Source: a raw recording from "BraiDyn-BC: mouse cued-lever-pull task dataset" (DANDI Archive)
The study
25 water-restricted, head-fixed mice were imaged over 15 sessions while trained to pull a lever with the right forelimb within 1 s of a tone and hold it for water. Rest and sensory stimulation under anaesthesia were also recorded.

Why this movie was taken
It is one of many task recordings, not chosen for its content; training day 15 of 15 (29 of 235 trials rewarded), awake female VG1-GC#125, VGluT1-Cre::Ai162, 220 days old. GCaMP6s in excitatory neurons reports population calcium, not single cells. Dorsal cortex through intact skull: olfactory bulbs top, visual cortex bottom, left hemisphere left. Left panel: blue-excited fluorescence. Right: blue minus violet dF/F against each pixel's 25th percentile in this clip, -6.6% (black) to +33.6% (white); brighter = more active, some vessel signal remains. Nine raw frames averaged per frame, about 0.3 s; 0-59.4 s excerpt; scale not recorded. Tones with successful pull: 12.3, 28.8 s (water 12.9, 29.2 s); missed tones: 3.9, 22.0, 35.6, 54.0, 59.0 s. Lever pulled 8.0-8.8, 12.9, 15.0-17.1 (intermittent), 18.8, 23.1-25.3 (intermittent), 29.2-31.9 (intermittent), 39.8-43.8 (intermittent), 47.1-50.2 s (intermittent). Licks: 8.1-8.5, 14.7-15.7, 29.4, 39.7-40.4, 47.3 s. Load-sensor movement was also logged.

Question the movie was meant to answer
How does activity across dorsal cortex relate to tones, pulls, licking, water and body movement, if at all?

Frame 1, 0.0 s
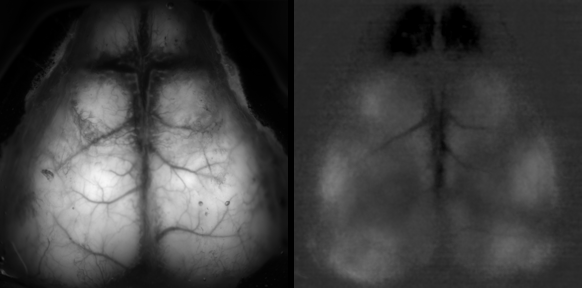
The dorsal cortex of an awake, trained mouse is quiet but not silent. No tone, pull or lick is logged yet, so what activity there is must be spontaneous or tied to behaviour outside those logs, such as whisking or posture changes.

GCaMP6s, expressed in VGluT1 excitatory neurons, brightens when spiking and synaptic input raise calcium. Through intact skull, each pixel pools many cell bodies, dendrites and axons, mostly superficial, and the slow sensor smears brief firing. Frontal motor areas help plan and drive forelimb and tongue movements, somatosensory areas receive touch and body feedback, and visual cortex lies posteriorly. Callosal and thalamic connections often make the hemispheres co-active. The task asks which areas follow the tone, the right-forelimb pull (controlled mainly by left motor cortex), licking, water or general movement.

Now most cortex sits near its low reference, with modest bilateral elevations in lateral cortex, probably whisker or face somatosensory, and in posterior, probably visual, cortex. A weaker frontal focus is clearer on the left, but without a pull it cannot be called forelimb preparation. Both olfactory bulbs fall below their own reference, perhaps a lull in sniff-driven mitral and tufted cell activity. Dark midline sinus and veins probably reflect residual blood signal.

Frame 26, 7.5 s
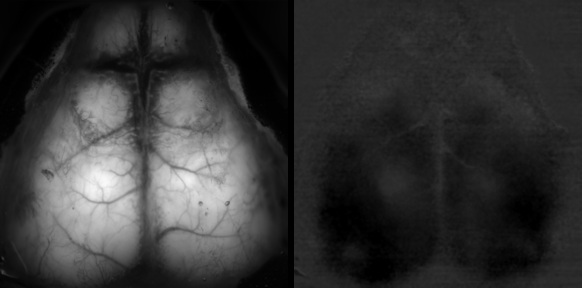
Without any pull or lick, the cortex passes through several bilateral activity patterns while the load sensor reads only 0.3-0.5 of its session average. Much of its variance therefore reflects internal state or small unlogged movements, such as of eyes or whiskers. Visual cortex fires first on both sides, reaching about 24% above reference at 0.3-0.6 s while frontal and central cortex hardly change. By 1.2 s excitatory networks beside the midline brighten from medial frontal to retrosplenial cortex, and central somatosensory cortex, low at first, joins by 1.5 s. That medial wave fades by 2.4 s, leaving far-lateral, probably whisker or face, cortex active, strongest on the left near 2.7-3.0 s. The olfactory bulbs swing above reference by 3.6 s, before the tone, perhaps through a change in sniffing, and fall back by 5.1 s.

About 1.2 s after the missed tone, both frontal areas and posterior cortex, mainly on the right, are modestly elevated. Since the earlier untriggered waves were stronger, this cannot be assigned to the tone.

By 7.5 s lateral and posterior cortex has dropped below reference, probably reduced synchronous firing. Midline and vein signal has reversed from dark to faintly bright, so blood changes may contribute. Left motor cortex shows no clear rise 0.5 s before the pull.

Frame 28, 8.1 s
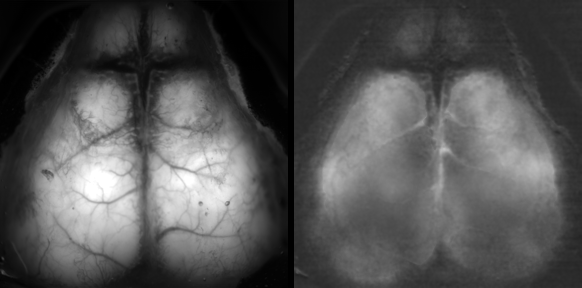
Frontal and orofacial networks in both hemispheres switch on abruptly around an uncued lever pull (8.0 s) and the first licks (8.1 s). At 7.8 s excitatory neurons brighten in a band from frontal motor cortex along the anterolateral, probably mouth and forelimb sensorimotor, margin, with a weaker retrosplenial rise, while posterolateral cortex is still below reference. Because each frame pools about 0.3 s, this onset could slightly precede the pull or overlap it.

By 8.1 s activity has spread into lateral somatosensory cortex, probably whisker or face, and weakly into visual cortex and the olfactory bulbs. The frontal peak eases slightly, and medial central cortex stays lowest. The sequence fits motor drive followed by sensory feedback and a broader arousal or movement signal, but the order alone cannot prove that.

The near symmetry argues against a purely left-hemisphere command for the right forelimb; bilateral tongue and jaw control probably contributes. The bright veins may reflect blood or brain movement, but the broad cortical rise is faster than a typical blood-flow response.

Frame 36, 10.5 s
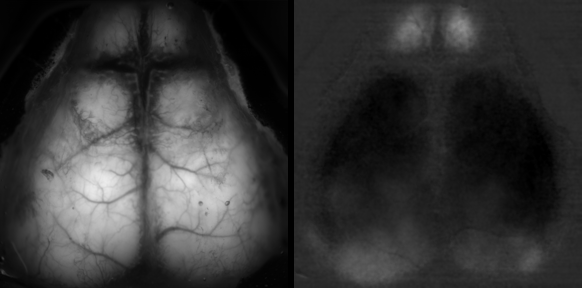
The movement-linked burst ends front to back, and most of dorsal cortex falls from near-global activity to below its reference within about 2 s. At 8.4 s, with the pull and licks under way, excitatory networks brighten in nearly every region, now including visual cortex. Once both stop, frontal motor cortex fades first, already dim by 9.0 s, while sensory areas outlast it. Separate foci persist to 9.6 s, one in left central cortex, possibly hindlimb or trunk somatosensory, and one further forward on the right, possibly forelimb. They suggest limb or posture feedback, not just right-forelimb drive, and GCaMP6s decay prolongs them.

The olfactory bulbs follow a different course, climbing from 9.0 s to a peak near 9.6 s as cortex falls, perhaps because sniffing resumes or intensifies after licking. By 10.5 s frontal and lateral cortex lie about 5% below reference, with weak posterior activity remaining. Raw fluorescence there falls by nearly the same amount, so residual blood absorption explains little of this dip and reduced synchronous firing fits better. The reference is itself a low level for this minute, so a fall below it need not mean active inhibition.

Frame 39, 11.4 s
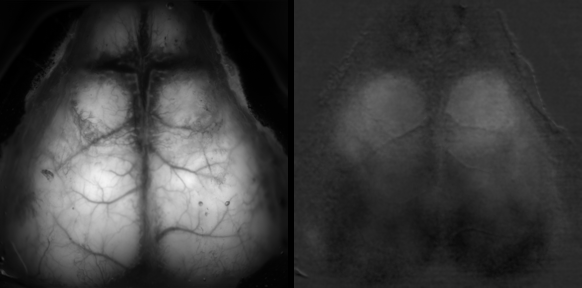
Frontal motor networks in both hemispheres rebound from deep suppression with no logged tone, pull or lick; the next tone is still 0.9 s away, so this is not a cue response. The trough first deepens in lateral somatosensory cortex at 10.8 s, while medial cortex begins to recover. By 11.1 s frontal excitatory neurons are back near reference, and by 11.4 s they rise above it, with activity extending into anterolateral, probably forelimb or mouth sensorimotor, cortex.

Activity in visual cortex and the olfactory bulbs falls meanwhile, so the pattern inverts along the front-back axis rather than rising everywhere. The bulbs' decline suggests weaker sniff-driven input. Faint edge shifts along the skull margin and veins at 11.4 s hint at slight movement, so an unlogged postural or facial action may recruit frontal cortex; spontaneous state change or anticipation is also possible. The near symmetry does not single out a right-forelimb command, and the speed favours neural activity over blood flow.

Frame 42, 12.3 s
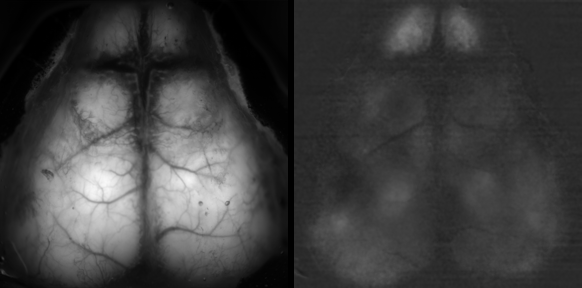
Frontal and lateral networks in both hemispheres fire a strong, brief burst and then fall quiet, all before a tone or pull could have triggered it. The frontal rise at 11.4 s was its onset. By 11.7 s excitatory neurons in frontal motor and anterolateral sensorimotor cortex reach about 30% above reference, with lateral somatosensory cortex recruited and visual cortex largely spared. The burst is weaker and more even by 12.0 s, and by 12.3 s most cortex is near reference.

It resembles the 8 s burst, yet without a logged pull or lick, so this frontal pattern is not specific to either. The midline sinus flares as it did with the 8 s pull, so a brief unlogged movement is plausible. However, the load sensor averages only 0.4 of its session mean around the burst, which argues against a large body movement and leaves facial movement or internal state open. Raw and corrected fluorescence rise by similar amounts across cortex, so most of the burst looks neural. Its loss of half in 0.3 s is still faster than typical GCaMP6s half-decays of about 0.4-0.65 s (PMC4177405), so blood changes may sharpen the fall.

The olfactory bulbs again brighten as cortex falls, probably through renewed sniffing. Paired central foci, perhaps hindlimb or trunk somatosensory, outlast the burst. Left posterolateral activity was already present at 12.0 s, so it is not clearly a tone response.

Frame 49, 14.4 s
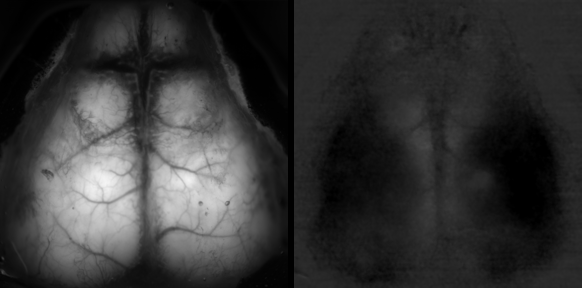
The mouse makes its rewarded pull while excitatory networks in frontal motor cortex are suppressed on both sides, so success needs no widespread frontal burst. After the 12.3 s tone, frontal and anterolateral cortex falls below reference by 12.6 s and is deepest around the pull and water at 12.9 s; left motor cortex shows no clear forelimb signal. A small motor population could still drive the pull, hidden in the average or by the previous burst's blood response.

Visual cortex rises bilaterally at 12.6 s, possibly with the tone, but posterior activity also outlasted the 8 s burst. A right central focus, present before the pull, peaks at 13.2 s. Being ipsilateral to the pulling limb, it better fits hindlimb, trunk or left-limb feedback.

Olfactory bulb activity also peaks near 13.2 s, then collapses by 14.4 s, probably as sniff-driven input wanes. Meanwhile frontal cortex recovers, lateral somatosensory cortex sinks, more on the right, and a weak medial band emerges. No licks are logged yet, so water delivery alone evokes no broad activation.

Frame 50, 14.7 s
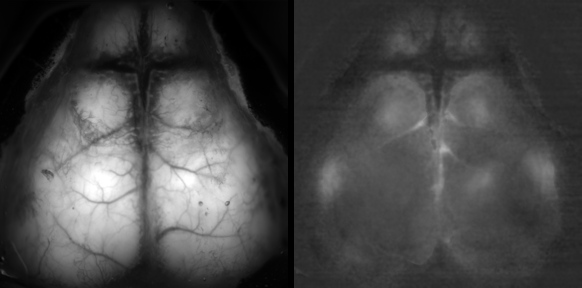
Excitatory networks in both hemispheres swing from suppression to activity within one frame as licking begins (14.7 s), about 1.8 s after the water and just before the next logged pull at 15.0 s. The rise has distinct peaks: paired frontal motor foci fit tongue and jaw drive, while paired far-lateral foci, probably face or secondary somatosensory cortex, fit mouth or whisker feedback. The near symmetry suits bilateral orofacial movement, though preparation for the coming pull may contribute.

The right central focus, already faint at 14.4 s, strengthens without a clear left partner, so limb or trunk posture may be changing too. Visual cortex rises only weakly, and right posterolateral cortex remains low. The olfactory bulbs brighten with cortex this time, perhaps because sniffing accompanies licking. The midline sinus and its tributary veins flash bright, so brain motion or blood probably inflates the diffuse rise; the separate off-vessel foci are stronger evidence of neural firing.

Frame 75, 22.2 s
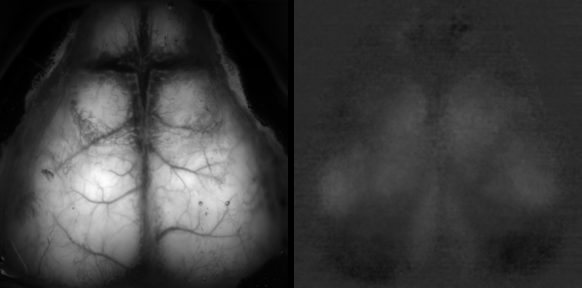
Cortical activity passes from frontal to central somatosensory and visual networks during the intermittent pull, then swings through a trough into a frontal-lateral rebound. Paired central foci, probably hindlimb or trunk, strengthen while the mouse is still licking at 15.0-15.3 s and remain strong after licking stops at 15.7 s, while frontal cortex fades and visual cortex stays moderately active. The earlier right focus now has a left partner and the load sensor reads about twice its session average, fitting whole-body posture feedback or arousal better than a right-forelimb command.

The olfactory bulbs peak near 17.1 s, sink by 18.0 s, then surge again at 18.6-19.2 s, when central and lateral somatosensory cortex is at or below reference. Bulb drive, probably sniffing, can thus rise without broad cortical activity. Frontal cortex shows no burst around the brief 18.8 s pull, so a short pull needs no large frontal response.

Frontal and lateral cortex recovers by 19.8 s, as central cortex stays low. By 21.0 s lateral, probably whisker or face, cortex is strong, especially on the left, without a logged action and with the load sensor near its lowest, so a facial movement is more plausible than a postural one. This pattern has largely faded by 22.2 s, 0.2 s after the missed tone, with no distinct tone response yet.

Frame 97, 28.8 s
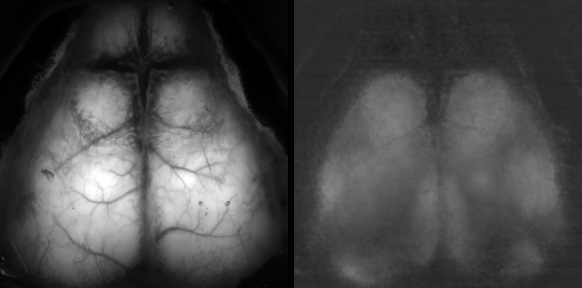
The mouse pulls at 23.1 s, just past the 1 s limit after the tone, so this "miss" may be a late response. Far-lateral cortex begins rising at 22.8 s, and by 23.4 s excitatory networks in both hemispheres are broadly active, especially in lateral somatosensory cortex. With no licks logged, licking is not required for such a burst. The sinus flares, but the raw signal over cortex exceeds the corrected one by only 2-3%, so blood or motion is a small part.

Although pulling continues to 25.3 s, frontal cortex is already back near reference by 24.3 s. Central somatosensory foci, stronger on the left by 25.5 s, and visual cortex stay active, fitting limb or posture feedback. The olfactory bulbs peak meanwhile, probably through intense sniffing, and have fallen by 26.7 s.

Frontal and lateral cortex then rebounds while central and visual cortex is low. Paired retrosplenial bands lead the next rise from 28.2 s, with frontal and central cortex following at 28.5 s, all before the tone. Within 0.3 s of the tone, frontal cortex steps from about 7% to 12% and far-lateral cortex from about 4% to 12%. Arousal, anticipation or unlogged movement thus started the rise, and the cue may have added to it.

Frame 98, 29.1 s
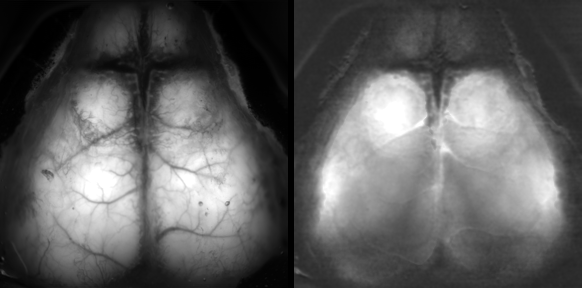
Frontal motor networks fire strongly on both sides 0.3-0.6 s after the tone (28.8 s), around the rewarded pull (29.2 s). The left side is clearly stronger: its frontal focus saturates the scale, while the right rises less. This is the first strong task-linked burst here with the asymmetry expected of a right-forelimb command, though left frontal cortex was also favoured at rest at 0 s. The modest earlier rise may have been preparation, but this jump is far steeper.

Far-lateral, probably face or secondary somatosensory, cortex brightens on both sides, fitting orofacial movement just before the first lick (29.4 s). Frame averaging may blend late tone response, pull and early tongue drive. Visual cortex stays low, so activation is selective; the olfactory bulbs rise only slightly. The sinus and vein edges flash, but raw and corrected signals agree within a few per cent over frontal and far-lateral cortex, so most of the rise there looks neural.

The 12.9 s success came while frontal cortex was below reference, so similar rewarded pulls can accompany opposite large-scale states.

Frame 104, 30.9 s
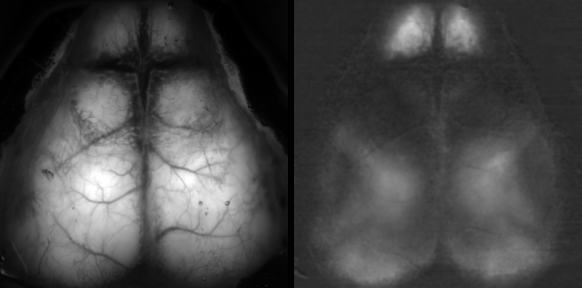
Activity passes from frontal motor to body somatosensory and visual networks while the mouse is still pulling intermittently, so the frontal burst marks movement onset rather than the whole pull. The left frontal peak collapses by 29.4 s and its asymmetry is nearly gone by 29.7 s, so any right-forelimb command was brief. Raw fluorescence collapses in step with the corrected signal, so the burst was mostly neural; the bright midline sinus fades later, by 30.6 s.

From 30.0 s, paired central foci stand out and extend anterolaterally as oblique bands, probably hindlimb or trunk through forelimb somatosensory cortex. Neighbouring, probably whisker, cortex stays dimmer, favouring limb or posture feedback over uniform arousal. Both sides respond, so feedback from the right forelimb alone is unlikely. Visual cortex also rises.

Olfactory bulb activity steps up at 30.3 s and is strongest at 30.9 s, after the lone lick and water, as frontal cortex reaches its low reference. This repeats the sequence after the 8 s and 23 s pulls, so it is not specific to reward.

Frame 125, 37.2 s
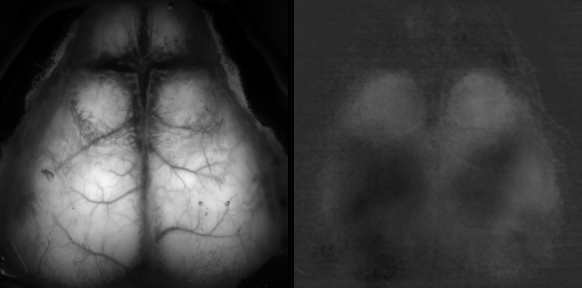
The cortex turns over from body-sensory to frontal-lateral activity once pulling stops (31.9 s), then the mouse misses a tone with only a moderate frontal response. By 31.8 s the central foci have dimmed, while visual cortex and especially the olfactory bulbs stay active; the bulbs are brighter than at 30.9 s, so their peak came later. By 33.0 s frontal and far-lateral cortex has recovered as central cortex is low, repeating the post-pull rebound, but most cortex dips again at 33.6 s.

At 34.2 s a right central focus stands alone. At 34.5 s bilateral frontal and far-lateral activity of about 10-13% joins it without any logged action, then declines until 35.4 s as the bulbs rebound, so bulb peaks need not follow a pull. The load sensor reads only 0.3 of average, arguing against a large postural movement.

In the first frame after the 35.6 s tone, frontal cortex steps from about 4% to 12%, far-lateral from 5% to 14%, and left posterolateral cortex and paired retrosplenial bands rise too. That timing allows a cue response, but the larger part of this pattern had appeared untriggered a second earlier. It fades by 36.9 s, and a new symmetrical frontal rise begins at 37.2 s without a pull, unlike the strong, left-weighted burst at 29.1 s.

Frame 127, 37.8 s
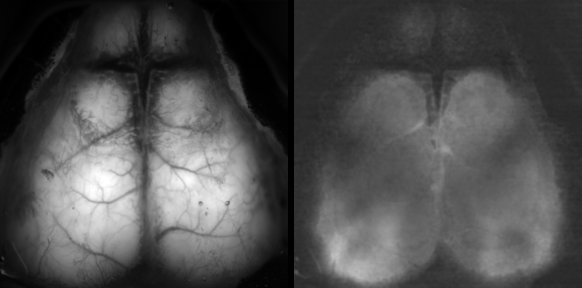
Visual cortex leads a brief, cortex-wide burst in both hemispheres, whereas the intervening strong bursts were mostly frontal or lateral. Visual cortex also fired strongly at 0.3-0.6 s, but then almost alone. By 37.5 s, within one frame, posterior excitatory networks jump from near or below reference to the top of the scale, more extensively on the left, while frontal and lateral cortex rise strongly too. Retrosplenial cortex beside the midline rises much less, and a sharp border with visual cortex favours area-specific firing over a uniform artefact.

No pull or lick is logged, and the tone came 1.9 s earlier, so a direct tone response is unlikely. The load sensor averages only 0.3 of its session mean, so a large body movement is also unlikely; eye or face movement, visual input or a surge in arousal remains plausible.

By 37.8 s most of the signal has collapsed, leaving posterolateral activity around a dimmer centre, perhaps higher visual areas outlasting part of primary visual cortex. The drop is fast for GCaMP6s, yet raw and corrected signals rise and fall together within about 3%, so little of the cortical peak comes from blood or motion. The olfactory bulbs rise only faintly.

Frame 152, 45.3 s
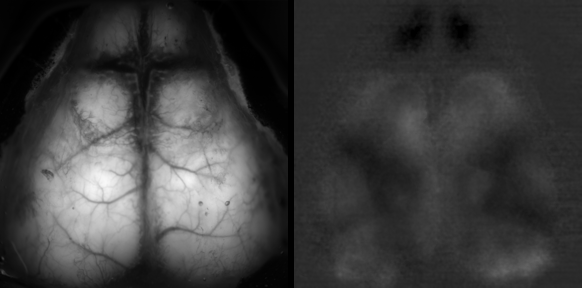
Dorsal cortex passes from its widest trough so far into an uncued pull with licking, then repeats the front-to-back turnover. At 39.0 s lateral and posterior networks are far below reference in both hemispheres and frontal cortex is spared most, probably reduced firing after the 37.5 s burst. Raw fluorescence falls further than the corrected signal only in visual cortex, so a delayed blood response is likeliest to matter there. Frontal and far-lateral cortex begins to rise at 39.3 s, about 0.5 s before the pull (39.8 s) and 0.4 s before the lick (39.7 s), and is strong by 39.6 s, fitting preparation or an earlier unlogged movement.

By 40.2 s frontal, anterolateral and especially far-lateral, probably face, cortex is active on both sides, fitting licking as well as the pull. The sinus flares as in other pulls.

While intermittent pulling continues, frontal cortex fades and paired central, probably hindlimb or trunk, foci dominate, stronger on the left by 42.9 s. The load sensor reads two to three times its average, supporting body feedback. The olfactory bulbs stay intensely active from 41.4 to 44.1 s without water, so reward is not needed. By 45.3 s they plunge below reference, probably as a sniffing bout ends, while a left medial frontal focus appears and posterior visual activity persists, mainly on the right.

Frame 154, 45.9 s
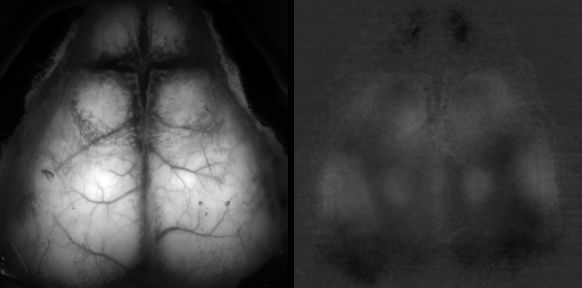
Somatosensory networks in both hemispheres are briefly recruited while the mouse has no logged tone, pull or lick, with the next pull still 1.2 s away. At 45.6 s excitatory neurons in paired far-lateral, probably face or secondary somatosensory, cortex brighten abruptly, and frontal cortex rises modestly. By 45.9 s both have weakened, while compact central foci, probably hindlimb or trunk, emerge on both sides, stronger on the right, where a faint focus was already present. An unlogged facial movement with at most a small postural adjustment would fit, since the load sensor averages only 0.4 of its session mean; slow GCaMP6s and frame averaging make the order tentative.

Visual cortex goes the opposite way, fading at 45.6 s and dropping below reference by 45.9 s, so this is a redistribution rather than general arousal. The left medial frontal focus peaks at 45.6 s and then dims; preparation for the coming pull is possible but unproven. Faint vein edges suggest slight brain motion, but the foci lie away from them. The olfactory bulbs partly recover from their trough.

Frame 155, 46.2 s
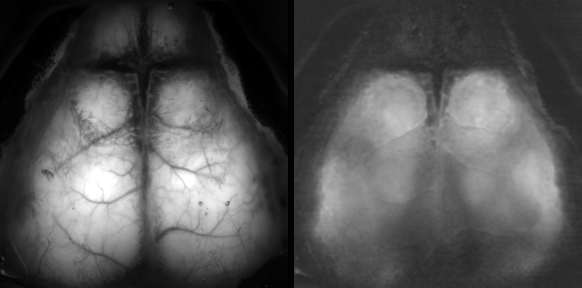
Frontal motor and lateral somatosensory networks in both hemispheres switch on together within one frame, about 0.9 s before the next logged pull (47.1 s) and with no tone or lick. This could be preparation for a self-initiated pull. However, similar frontal bursts occurred without a pull, and the near symmetry does not single out a right-forelimb command, so unlogged facial or postural movement is at least as likely.

The far-lateral, probably face or secondary somatosensory, foci strengthen again, more on the right. The central, probably hindlimb or trunk, foci also rise, so the small foci at 45.6-45.9 s may have been the start of this movement. Retrosplenial cortex rises least, while visual cortex only recovers from suppression and the olfactory bulbs return near reference, so recruitment favours sensorimotor areas.

The anterior sinus stays dark, unlike in several earlier bursts, favouring neural firing over blood, though thin vein edges suggest slight brain motion. The round frontal borders follow the bright, vessel-bounded patches in raw fluorescence, so they need not mark functional boundaries.

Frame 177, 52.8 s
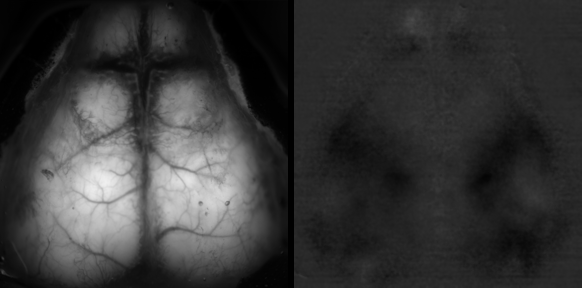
Sensorimotor cortex sustains its frontal activity into this uncued pull (47.1-50.2 s), turns over front to back, then produces another strong burst without any logged action. Frontal firing stays near 20% from 46.2 s until pull onset and drops to about 13% by 47.4 s, just after pull onset and a lick. This fits preparation or an earlier unlogged movement, but the symmetry still shows no right-forelimb command.

Frontal cortex is below reference by 48.3 s despite continued pulling. The paired central, probably hindlimb or trunk, foci weaken, then strengthen again as pulling resumes, so they are not one slowly decaying response. The load sensor reads two to three times its average, making renewed limb or posture feedback likely. The olfactory bulbs peak near 48.9 s, and visual cortex near 51.0 s, after the pull.

By 51.9 s frontal and far-lateral cortex rises again, and at 52.2 s both fire strongly on both sides (about 25% and 21%) while two compact central spots stay low. No tone, pull or lick is logged, the load sensor falls to 0.2, and the sinus barely flares, so facial movement or internal state fits better than a body movement. The burst collapses by 52.8 s, leaving frontal cortex near reference, with no build-up 1.2 s before the tone. The central and lateral troughs probably reflect reduced firing.

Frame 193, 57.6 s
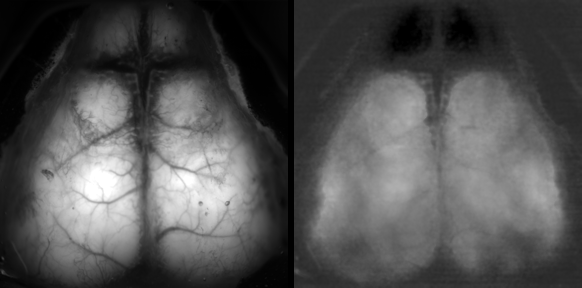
Excitatory networks in both hemispheres climb out of quiet into broad, sustained activity with no logged pull or lick, so the mouse misses the tone (54.0 s) while its cortex is active, not silent. The rise starts before the tone: by 53.7 s a medial band from frontal to retrosplenial cortex has brightened, along with posterolateral cortex, much like the untriggered wave at 1.2 s. The medial band strengthens in the frame that begins with the tone, but a tone contribution cannot be separated from that trend.

Activity then spreads to far-lateral, probably face or whisker, cortex, broadest on the right at 55.2 s, and frontal cortex surges to about 18% on both sides at 55.5 s. A left central focus, probably hindlimb or trunk, stands out by 55.5 s. After a partial dip at 56.7 s, nearly all cortex except posterior visual areas rises again by 57.6 s.

The olfactory bulbs sink to their low reference meanwhile, probably through weak sniffing, which argues against a uniform optical artefact. The dark anterior sinus also favours neural firing. The load sensor stays at 0.2 of its average, among the lowest readings here, so internal state or facial movement is a likelier driver than posture.

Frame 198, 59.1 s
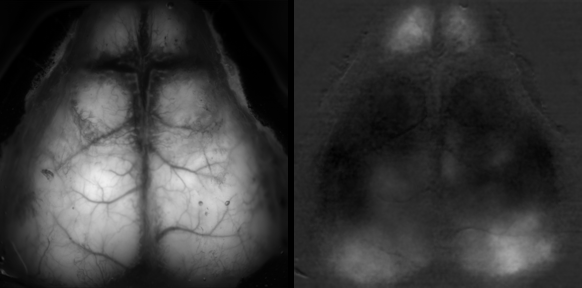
Sensorimotor networks complete the burst and front-to-back turnover without a logged pull or lick, so the whole sequence can run outside the task's recorded actions. At 57.9 s excitatory neurons in far-lateral, probably face or secondary somatosensory, cortex and in frontal motor cortex peak, with the left frontal side clearly stronger. This weakens the 29.1 s reading: left-weighted frontal firing is not specific to a rewarded right-forelimb pull. A small unlogged limb movement remains possible, though the load sensor stays low.

Retrosplenial cortex peaks and falls with frontal cortex, and by 58.5 s central, probably hindlimb or trunk, foci outlast both, more clearly on the left. The olfactory bulbs flip from their low reference to moderate activity between 57.9 and 58.8 s, probably as sniffing resumes.

By 59.1 s frontal and lateral cortex is below reference, with part of the raw fall due to delayed blood flow, while visual cortex brightens, more on the right. A weaker rise had begun around 58.8 s, but right visual cortex nearly doubles in the first frame after the 59.0 s tone, so a cue contribution cannot be excluded.

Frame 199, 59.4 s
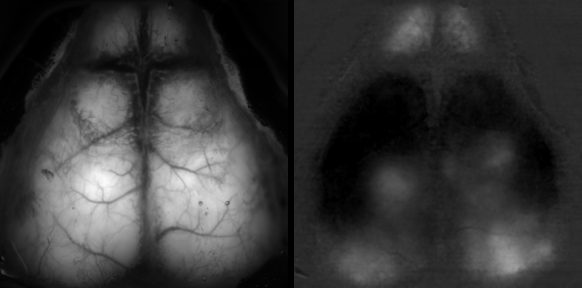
Somatosensory networks are re-engaged locally while the frontal trough deepens, so this last missed tone (59.0 s) draws no visible frontal motor response by the end of the excerpt. Frontal and anterolateral cortex sinks further on both sides, most on the left, the side that fired harder at 57.9 s. A stronger burst leaving a deeper trough would fit reduced firing plus a delayed blood response; raw fluorescence falls further than the corrected signal, so blood certainly contributes to the uncorrected dip.

Within that trough, excitatory neurons brighten in a compact left central focus and a weaker right one lying further forward and more lateral. The two are not mirror images, as at 9.6 s, so they probably represent different body parts, perhaps left trunk or hindlimb cortex and right forelimb cortex, during a small postural adjustment. Both were already present at 58.5 s, before the tone, so the tone did not create them, though they strengthen slightly after it. The small right medial focus fades.

Visual cortex stays active, still mainly on the right, and olfactory bulb activity persists, probably with continued sniffing.

